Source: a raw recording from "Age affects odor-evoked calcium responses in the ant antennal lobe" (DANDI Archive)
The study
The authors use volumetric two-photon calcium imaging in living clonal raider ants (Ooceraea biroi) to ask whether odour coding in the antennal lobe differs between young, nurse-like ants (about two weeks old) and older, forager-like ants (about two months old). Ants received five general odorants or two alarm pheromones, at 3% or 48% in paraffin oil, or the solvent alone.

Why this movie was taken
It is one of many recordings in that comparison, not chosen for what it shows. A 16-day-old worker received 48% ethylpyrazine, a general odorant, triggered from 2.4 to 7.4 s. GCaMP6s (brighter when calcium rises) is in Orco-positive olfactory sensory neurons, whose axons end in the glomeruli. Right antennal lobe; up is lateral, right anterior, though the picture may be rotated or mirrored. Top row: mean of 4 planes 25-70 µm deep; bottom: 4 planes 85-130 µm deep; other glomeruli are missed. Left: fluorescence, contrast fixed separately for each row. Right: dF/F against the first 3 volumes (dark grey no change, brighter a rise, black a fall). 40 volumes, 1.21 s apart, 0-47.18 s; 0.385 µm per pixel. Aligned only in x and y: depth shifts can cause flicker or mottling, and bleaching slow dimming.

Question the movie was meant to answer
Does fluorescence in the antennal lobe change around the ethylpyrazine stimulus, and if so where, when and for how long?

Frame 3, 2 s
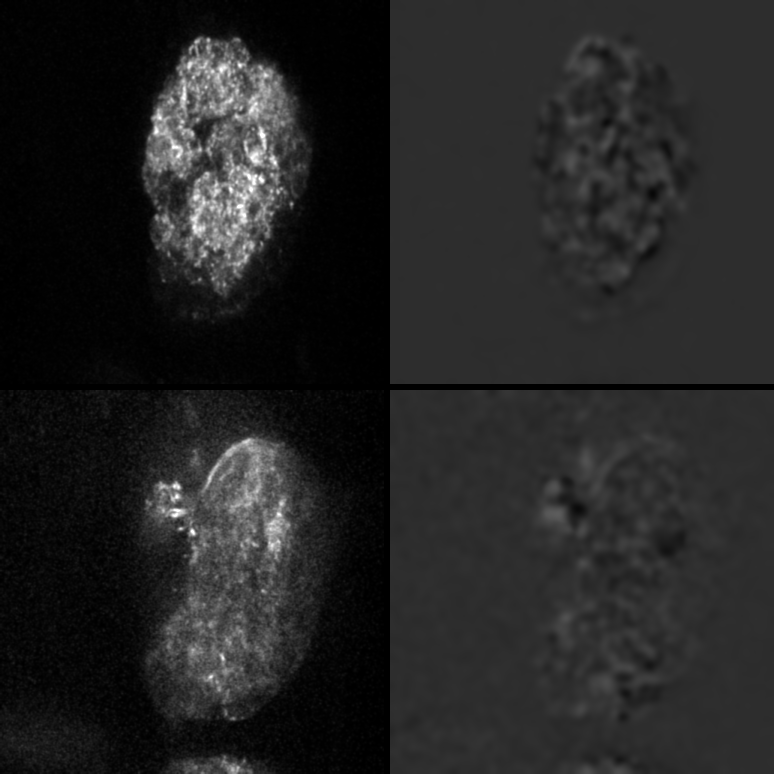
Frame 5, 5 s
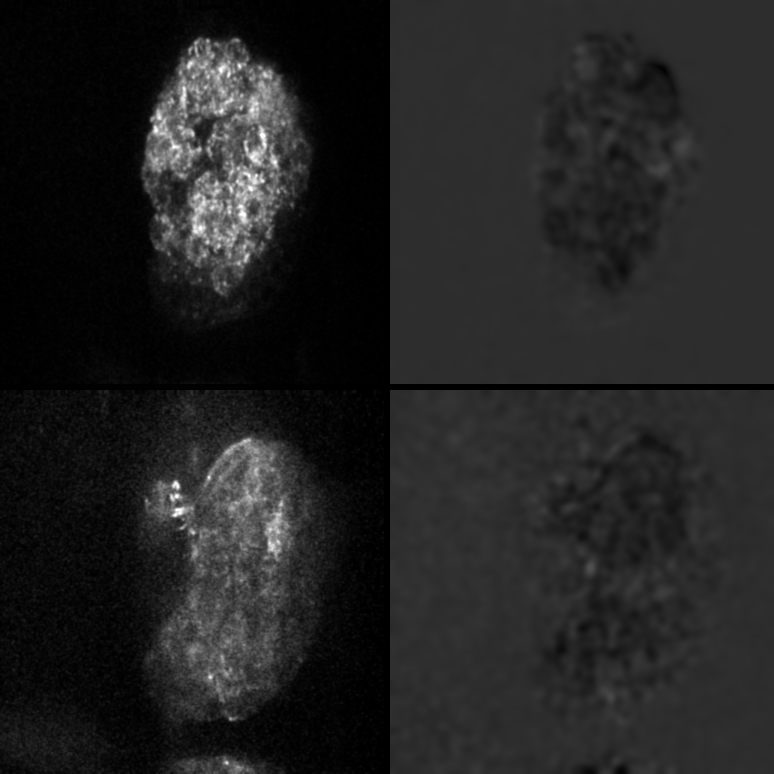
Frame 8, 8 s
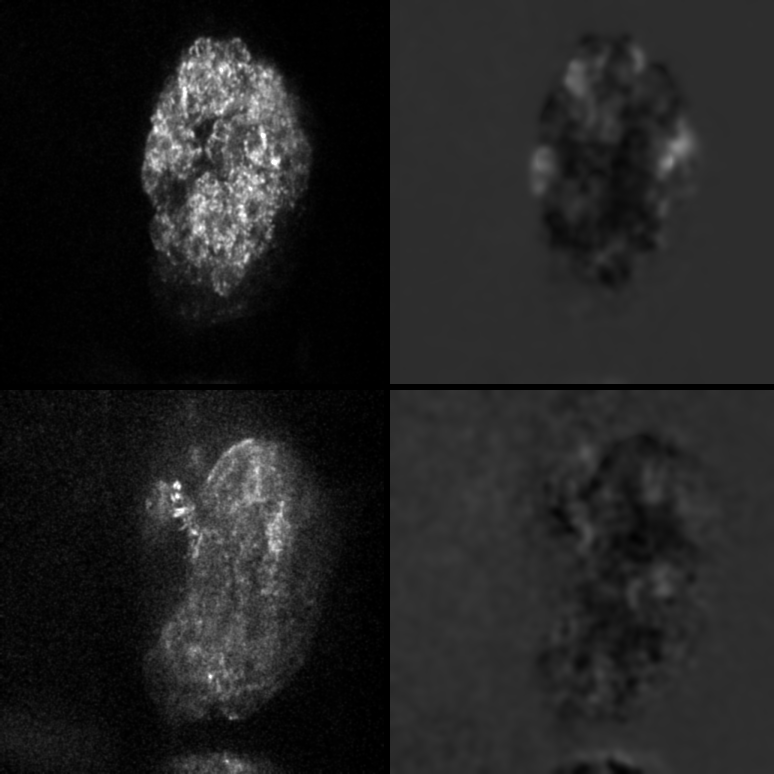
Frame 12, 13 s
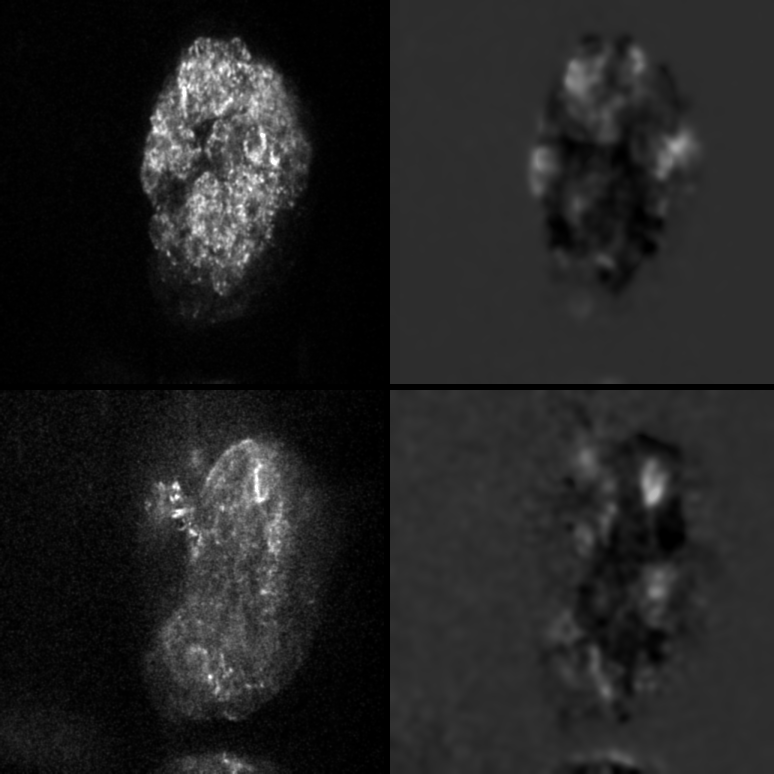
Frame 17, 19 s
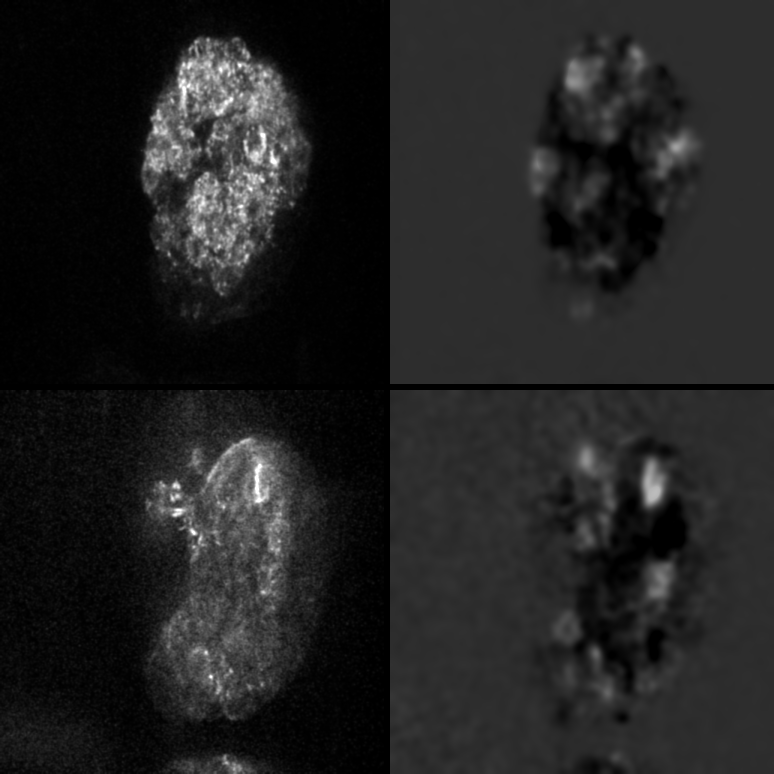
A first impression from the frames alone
Late, thin, non-decaying streak: a possible separate slow or OFF-like input. The frames show no distinct streak through 7 s, a faint one at 8 s, a clear one at 10 s and a near-plateau by 13 s, after the valve closes at 7.4 s and 3-4 s after the shallow anterior cluster. In resting fluorescence it becomes a thin straight line rather than a rounded glomerulus, and it stays bright to the end. The notes report the same timing in a second ethylpyrazine trial and no rise with an alarm pheromone. From established knowledge, spikes pass along axons before reaching terminals, so a bundle feeding the early clusters should not lag them; if this is a bundle, it should serve a different, slower input. Inference: a low-affinity or slow receptor class, or an OFF-like response. OFF is weaker if odour reaches the antenna late, because the shallow onset already lags the trigger by about 3 s. A tract slipping into the planes during an odour-evoked movement remains possible.

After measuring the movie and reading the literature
A deep odour response that starts late
In one ant, a deep, elongated patch of smell-sensing nerve endings brightened 2-3 seconds later than shallower patches in both trials with a food-type odour, which looks like a real but ordinary late response; why it is late was not tested.

Several tests the cause would need could not be run: single planes, a reference dye, solvent trials, doses and pulse lengths. No matching streak was found in the two other ants given ethylpyrazine (0 of 2). What follows concerns one ant.

In that ant a deep structure brightened late in 2 of 2 ethylpyrazine trials and in 0 of 1 alarm-pheromone trial. In this movie it is flat through frame 7 and half-risen at 9.5 s, against 6.6 s for the shallow anterior cluster. The second trial gives 9.6-9.7 s.

Two parts of the first description fail. The change fills an oval of about 17 by 7 um with the bright line as one edge, which resembles a glomerulus more than a passing tract. And it does decay in the second trial, to 0.48 of peak, close to the shallow cluster's 0.38-0.40; here it keeps 0.93.

Depth drift was the serious rival. The texture drifts throughout, the anterior patch fades to 0.59 and a ring glomerulus appears. The line was already bright at rest in the ant's other two trials, so here it began partly out of plane. Removing texture components cuts the step from 0.64 to 0.17 here and from 0.38 to 0.17 in the second trial. Those results count against me.

A direct test favours a real response. Frames 7 and 10 of this movie match in texture outside the responding area as well as adjacent resting frames do, yet the line rises from 1.01 to 1.60. In the second trial the brain jumped back toward its starting depth at frames 15-17; the oval stayed at about 1.40, against 0.96 at the start. The thin line did dip, from 1.36 to 1.27, so it is partly depth-sensitive. Averaging four planes could still hide a small local tilt.

The mechanism is inferred. Stray light and shallow glomeruli respond from about 5 s, so a 5-s pulse probably acts until about 10 s, and the line starts at about 8.5 s, before that end. An OFF response is therefore unlikely but not excluded, because the recorded trigger ends at 7.4 s. A neighbouring oval in the second trial is equally late, which argues against one special slow input. Less sensitive glomeruli joining as odour builds up is the simplest reading.

The source paper counts ethylpyrazine glomeruli but plots only six others. Glomeruli with different peak times, some after odour ends, are already described in Camponotus projection neurons. What is left as new is one example in sensory axons, with a longer lag, in one ant.

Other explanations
1. Depth shift alone: about 10%. For: drift is plain, the line is bright at rest in the ant's other trials, regression and the frame 15-17 dip. Against: the depth-matched frames and the return jump. A small local tilt not seen in the masked texture is not excluded. Drift as a contributor to non-decay in this movie: likely.
2. OFF response: about 7%. For: t20 of 8.1-8.6 s follows the recorded trigger end at 7.4 s. Against: stray light beside the lobe and the shallow cluster start at about 5 s, so odour probably acts until about 10 s (inferred); shallow signals still rise until about 11 s. Only different pulse lengths would decide.
3. Special slow receptor class or separate slow input: about 8%. For: the lag repeats. Against: another deep domain shares it, and onsets form a graded series 6.2-8.0 and 9.5-10.5 s.
4. Plane timing in a volume: at most 1.2 s, and a deep alarm-pheromone glomerulus has t50 8.2 s against 7.6 s for its shallow part, so it cannot give the whole 2-3 s lag.
5. Bleaching, saturation, repeated frames: excluded as the cause.

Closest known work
PMC2841603 (opened), nearest: ant Camponotus fellah antennal lobe; time to peak differs among glomeruli and odours, some peak several hundred ms after a 1-s pulse ends, with slow return or prolonged tonic parts. Differs: projection neurons, another species, shorter delays. Left as new: only the example in sensory axons of O. biroi with a 2-3 s lag, in one ant.
PMC11265976 (opened): source paper, same preparation, no latency analysis for ethylpyrazine.
PMC12758820 (opened): delivery hardware gives slow rise and decay for the least volatile compounds; a possible cause of slow build-up, not shown for ethylpyrazine here.
PMC3499765 (search opening only): Drosophila sensory neurons, asks whether receptor families give different dynamics.
PMC8270923 (opened by keyword, no passage matched): Xenopus sensory axons, abstract only.
The authors' 2023 paper on alarm coding was not found by search.

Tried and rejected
Pure tract: not supported, the change fills an oval, though a bundle at its edge remains possible. Pure drift: disfavoured by depth-matched frames and the return jump. OFF timing: disfavoured, not excluded. Texture regression: inconclusive and partly unfavourable. Automatic regions in other ants: no matched streak; dark-background regions with F0 near zero discarded. Plane-by-plane test impossible. Could processing have made it? The 4-plane mean over 15-um spacing can turn a depth shift into apparent brightening, and the first-3-volume baseline shows such change as dF/F; it cannot alone explain matched-depth frames. Display scaling is fixed and the step is in the fluorescence panel too.

